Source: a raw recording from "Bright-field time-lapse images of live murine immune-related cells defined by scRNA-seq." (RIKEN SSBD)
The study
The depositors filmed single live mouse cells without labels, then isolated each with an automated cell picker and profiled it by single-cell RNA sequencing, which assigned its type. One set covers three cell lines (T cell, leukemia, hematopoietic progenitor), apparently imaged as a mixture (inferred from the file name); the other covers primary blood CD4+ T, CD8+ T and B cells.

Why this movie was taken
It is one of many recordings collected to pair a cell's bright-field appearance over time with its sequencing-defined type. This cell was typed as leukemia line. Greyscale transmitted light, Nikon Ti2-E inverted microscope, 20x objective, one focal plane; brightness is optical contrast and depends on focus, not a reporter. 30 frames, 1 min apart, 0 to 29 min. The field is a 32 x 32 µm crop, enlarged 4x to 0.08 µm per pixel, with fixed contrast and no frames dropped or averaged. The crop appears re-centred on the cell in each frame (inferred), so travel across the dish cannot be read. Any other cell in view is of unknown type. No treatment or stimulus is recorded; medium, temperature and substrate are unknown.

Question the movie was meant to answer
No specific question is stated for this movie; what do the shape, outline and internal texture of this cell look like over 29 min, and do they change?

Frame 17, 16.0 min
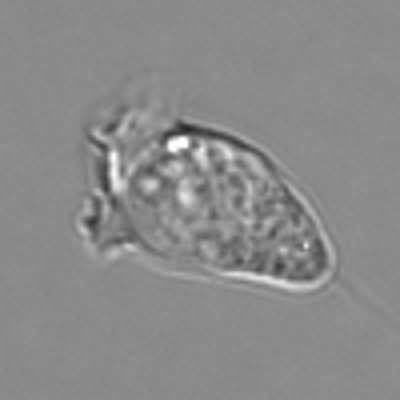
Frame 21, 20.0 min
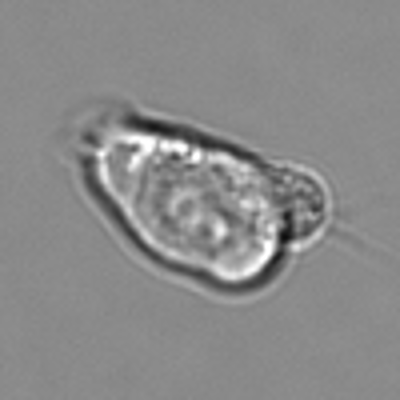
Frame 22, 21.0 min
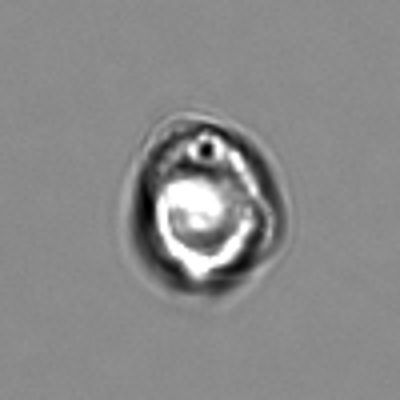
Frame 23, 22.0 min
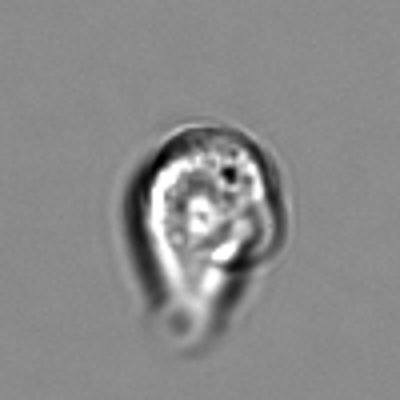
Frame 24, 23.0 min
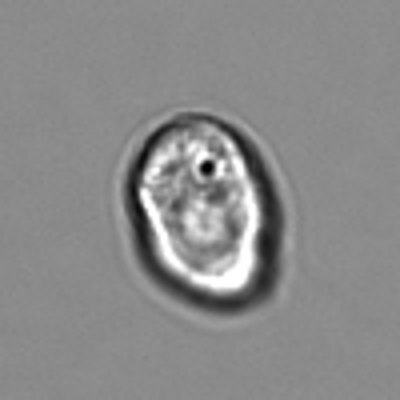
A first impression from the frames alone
A 20 µm return toward the strand within a minute, probably tether recoil. Seen: the cell stalls, slips back 2–3 µm from 18 to 20 min, then a compact object lies about 20 µm back near the strand line. The old rear site is empty. A strand in the old direction is seen again, clearly by 26 min. Inference: front adhesion failed while the rear fibre held, so a tether drawn out over about 50 µm stored enough tension to move the whole cell. Retraction fibres are usually described as being left behind or snapping, so a tether that undoes nearly half the journey would be notable. Detachment with fluid drift and a tracking switch remain open.

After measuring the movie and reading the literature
Crawling leukemia cell jumps back along its strand
In one movie, a mouse leukemia cell that had crawled about 50 µm while trailing a thin strand was found, one minute later, 21 µm back in the direction of that strand, probably pulled by it after its front let go, although the pull itself was not filmed.

What could not be tested comes first. The jump fell between two frames, nothing cut or labelled the strand, the uncropped field is not available, and this is one event in one cell. The displacement is measured; its cause is inferred.

A mouse leukemia cell crawls for about 18 minutes, trailing a thin strand. It stalls, slips back about 2 µm, and one minute later a compact cell lies well behind. Because the crop follows the cell, I recovered travel from the fixed background texture: 266 of 435 frame pairs fit one map within 0.33 µm, and all 20 pairs between frames 17-21 and 22-25 agree, although 30 of 189 pairs across the jump do not. Net advance was 52 µm and the jump back 21.2 µm.

The jump points along the strand to within about 10 degrees by every usable fit. An apparent 0.4 degree match used an anchor chosen after the fact, and I do not rely on it. In frames 22-24 a faint line leaves the cell on the strand side; frame 25 is at noise level. On the far side, where the strand of a cell that had gone on should run, frames 22 and 23 show none. The old rear site is empty.

Several measurements count against a simple recoil. The line is several times fainter after the jump. It later lies parallel to the outbound trail, so it may be an old strand on the dish. Frames 19-20 show two strands and unstable fits. The area minimum, 182 µm2, is modest against earlier values down to 203, and the cell had rounded at frames 2 and 10 without jumping. Its dark spot looks stronger afterwards, which leaves room for a switch of tracked cell. A sister leukemia cell crawls up to 18 µm/min, and a round progenitor moved 20 µm in two minutes.

The images are single-plane and unaveraged, and enlargement or contrast cannot create a 21 µm shift. The depositors' cropping could, by re-centring on a different cell, and the one-minute interval hides the path.

I put recoil after loss of front adhesion at about 65%. Published tether forces of tens of piconewtons far exceed my drag estimate, so unusual stored tension is not needed. The record does not mention it. The nearest known case is trypanosomes returning on nanotubules when flow stops (PMC10032539). What would be new is a cell pulled back by a strand drawn during its own crawling. No other opened movie offered such a strand (0 of 5).

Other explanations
1. Tracking switch to another cell, about 12%. For: abrupt change of look; the dark spot is stronger after (LoG 52-66 vs at most about 42 before); the strand is several times fainter; the old front site is never seen again. Against: old rear site empty; the new cell sits about 1-2 µm off the extended strand line, inside its own width; no strand on the far side, though a snapped or out-of-focus one could be missed. Rear dark spots at frames 10, 11, 19 resemble the later one but do not prove identity.
2. Detachment with fluid drift, about 11%. For: the round progenitor's 20 µm in 2 min. Against: direction near the strand; small, differently directed later steps. No particle was in view to test flow.
3. Active crawling back, about 10%. For: 18 µm/min in a sister leukemia cell. Against: this cell never exceeded 7.5 µm/min otherwise and shows no front at frame 22.
4. Stage or registration jump, about 2%. Against: pair closure and simultaneous shape change. If the texture belongs to the optics and not the dish, strand alignment tests only the component across the strand.

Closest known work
Nearest: PMC10032539 (opened at passages). Trypanosoma cruzi epimastigotes dragged up to tens of microns by flow on membrane nanotubules return near their start when flow stops. Same: an anchored membrane tether brings a whole cell back over a similar distance. Different: organism, and imposed flow draws the tether. Left as new, if the reading is right: a blood-lineage cell undone by a strand it drew while crawling.
PMC8230032 (opened at passages): neutrophil tether mechanics, about 45 pN; even long tethers retract given time, though long detached tethers do not retract quickly. Rolling or pulled cells.
PMC4928115 (opened at passages): load-bearing neutrophil tethers 2-30 µm; a break gives a forward microjump under flow.
PMC6414652 (opened at passages): slingshot migration; rear adhesion fails, matrix recoils, the mesenchymal cell moves forward.
PMC10165398 (opened at passages): rounding after de-adhesion leaves retraction fibres; no long translocation in the passages read.
PMC7617726 (opened at passages): retraction fibres and membrane tension in migrasome formation; no cell recoil in the passages read.
PMC9786993 (abstract only): fibres left in the wake.

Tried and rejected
Crop position as travel: impossible; background texture used instead. First strand fit at frames 22-23 gave stray angles of 14 and 59 degrees; a second fit, restricted to lines outside the cell with mirrored-frame nulls, was used, so detection at 22-24 depends on that fit. Strand fits at frames 19-20: unstable, not used. The 0.4 degree direction match from a post hoc anchor: withdrawn as a precision claim. Rounding as proof of detachment: rejected, because frames 2 and 10 also show a rounded, thick-haloed cell without a jump (opening sheets). Granule identity: inconclusive. High-gain view: saturated. Plate6_52 50 µm step: unmeasured.

